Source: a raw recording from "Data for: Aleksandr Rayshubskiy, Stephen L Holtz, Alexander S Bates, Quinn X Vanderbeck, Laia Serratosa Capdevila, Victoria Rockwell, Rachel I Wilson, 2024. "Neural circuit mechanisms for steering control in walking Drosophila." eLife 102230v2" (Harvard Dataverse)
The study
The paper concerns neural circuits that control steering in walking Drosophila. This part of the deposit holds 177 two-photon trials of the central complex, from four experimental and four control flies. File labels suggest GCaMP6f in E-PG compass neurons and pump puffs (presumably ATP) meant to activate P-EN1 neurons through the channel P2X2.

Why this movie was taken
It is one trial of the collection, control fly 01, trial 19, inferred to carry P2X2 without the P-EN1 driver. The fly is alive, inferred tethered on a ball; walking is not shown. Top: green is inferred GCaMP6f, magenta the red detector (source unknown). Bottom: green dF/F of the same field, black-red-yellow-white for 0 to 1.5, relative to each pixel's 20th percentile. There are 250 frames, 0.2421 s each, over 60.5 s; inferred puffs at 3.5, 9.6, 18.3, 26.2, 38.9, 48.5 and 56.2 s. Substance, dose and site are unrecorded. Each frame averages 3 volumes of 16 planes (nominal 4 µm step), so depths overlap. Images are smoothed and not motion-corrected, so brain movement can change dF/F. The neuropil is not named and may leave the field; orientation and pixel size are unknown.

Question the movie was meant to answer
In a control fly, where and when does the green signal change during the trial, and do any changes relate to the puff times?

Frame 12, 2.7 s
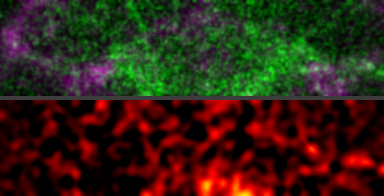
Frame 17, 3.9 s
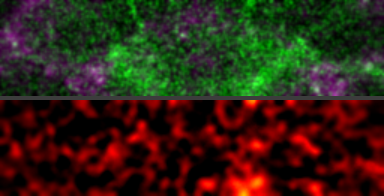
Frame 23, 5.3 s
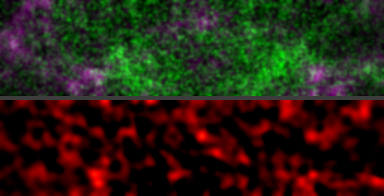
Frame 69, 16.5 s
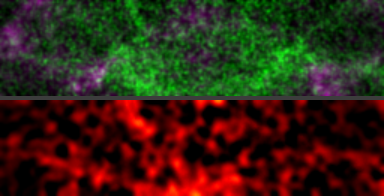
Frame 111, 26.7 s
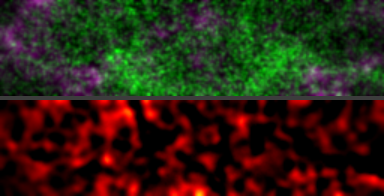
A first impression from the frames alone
Between episodes no bump is seen anywhere else in the visible neuropil. Established work has an E-PG bump that persists and moves around the ring. Here the lower arc goes dark between episodes (for example 5.1, 15.6, 24.1, 31.1, 36.2, 51.8 and 56.9 s). No comparably strong patch then appears in the upper arc or flanks, which show only weak mottling. Activity enters the opposite flank but is not seen to continue around the upper arc to the strand-side flank. Either most of the ring lies below the field, so the bump leaves and re-enters across the cut edge, or the bump collapses and re-forms about every 5 s. The second would be bump extinction rather than rotation, and the notes have not separated the two.

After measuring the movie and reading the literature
Compass bump: weak left signal in half the gaps
In this control fly the bright patch of compass-neuron activity fades from the lower edge of the view about every five seconds, and in five of ten gaps a much weaker signal persists on the left of the ring, while three gaps show almost nothing, so these images cannot say whether the patch then goes out or is hidden.

Whether the bump collapses or leaves the view cannot be decided here: the single planes, full ring and walking trace needed are not in the movie. One test also went against the tidy reading. A left-flank signal follows 6 of 11 lower-arc episodes, which is no more than shifted traces give (5.1 on average, p=0.34).

E-PG neurons normally carry one localised bump that moves round the ellipsoid body as the fly turns (PMC5440168). The first reader saw the lower arc go dark between episodes with nothing comparable elsewhere. The rhythm is real: 11 peaks, 5.35 ± 1.02 s apart, and a dark lower arc in 44% of frames. No equally strong patch replaces it.

But 'no bump anywhere else' is too strong. In 5 of 10 gaps the mean of the left sectors lies above the 95th percentile of a matched right-upper control; 52% of gap frames pass, against 6% for the control. On average the left sectors carry 0.081 dF/F in gaps and 0.008 in episodes, and a left strand, presumably E-PG axons, rises too. At 43-46 s the activity clearly passes from the lower arc along the left flank, falling from 1.07 to 0.16. The signal is several-fold weaker than the lower-arc bump.

Three gaps, starting near 5.1, 50.8 and 56.4 s, are almost dark for about 2-3 s. Gall-tract signals also fall in gaps, though background does so as well. These speak for a real drop or for a bump out of view.

Imaging geometry could produce much of this. The patch is strongest at the last image row, so it is cut off; depths are averaged, whereas the authors resliced to coronal sections. Near-dark frames make up 20.4% here and 12.0% in fly 17, which has a similar view, but 0.4% and 1.6% in fly 19 and fly 02 trial 16, where more of the ring is in view. That is 4 movies from 4 flies, and fly and activity differ as well as view. Motion regression weakens the right-upper control effect (p=0.017 without, 0.12 with) but leaves the left one; focus changes remain uncorrected.

I favour position and visibility over extinction at about 55%. The nearest paper opened is the source itself, which already discarded trials with a faded bump, and amplitude is known to vary with angular velocity. What is left is a description of one trial: low interest.

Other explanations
(1) Bump leaves below the cut edge (full rotation or dwelling out of view) as the main account of the dark gaps: about 20%. For: response maximal at the last row; 3 near-dark gaps. Against: 5 of 10 gaps have left activity inside the field. It overlaps with the best explanation.
(2) True fall in amplitude or collapse and re-formation as the main account: about 20%. For: the 3 near-dark gaps, low left amplitude, and the source paper's exclusion of trials with faded bumps. Against: left signal in 5 of 10 gaps; near-dark frames are rare in the two movies with more ring in view. Cannot be tested without single planes.
(3) Motion, focus or averaging produces the gap-time left signal: about 5%. For: 5-7 px recurring motion, no z correction; right-upper also rises without regression (p=0.017). Against: survives registration and regression; no right-strand change; no matching pattern seen in the red kymograph, though red left maxima within gaps reach 0.16, so red is a weak control.
Puffs: 11 episodes against 7 puffs; timing was not tested.

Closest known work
Nearest opened: PMC12279373, the source paper. Same: single bump, spontaneous movement, fading recognised as a trial-exclusion criterion. Differs: full resliced ring; no analysis of this trial or of fading.
PMC5440168 (opened at passages). Same: moving E-PG bump whose amplitude varies with angular velocity; it cites Seelig and Jayaraman 2015 for maintenance of bump position without visual and self-motion cues. Differs: whole ring and behaviour recorded.
PMC10881393 (opened at passages): EPG phase methods, nothing on extinction in those passages.
Seelig and Jayaraman 2015 and Green et al. 2017: guessed ids unavailable, not read.
Left as new: only the description of this trial's gaps, which is not a new phenomenon as far as shown.

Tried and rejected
General reversal on the left flank: rejected as a rule after 6 of 11 post-episode signals matched the shifted null (p=0.34). The 78% against 29% comparison used unequal sector numbers and was replaced by 52% against 6% with four sectors each. First registration failed on a function argument and was replaced. NMF mixed a left component with faster, probably motion-related oscillation and is not used. Total visible fluorescence (CV 0.06) did not discriminate. Gall-tract signals follow the lower arc (right r=0.80, left r=0.39), which by itself could favour falling activity in gaps, but the right outer background also follows (r=0.44), so they are not decisive. Left lower flank (130-175, rows 75-93) is equal in gaps and episodes (0.08). The left region was noticed and then tested in the same movie.

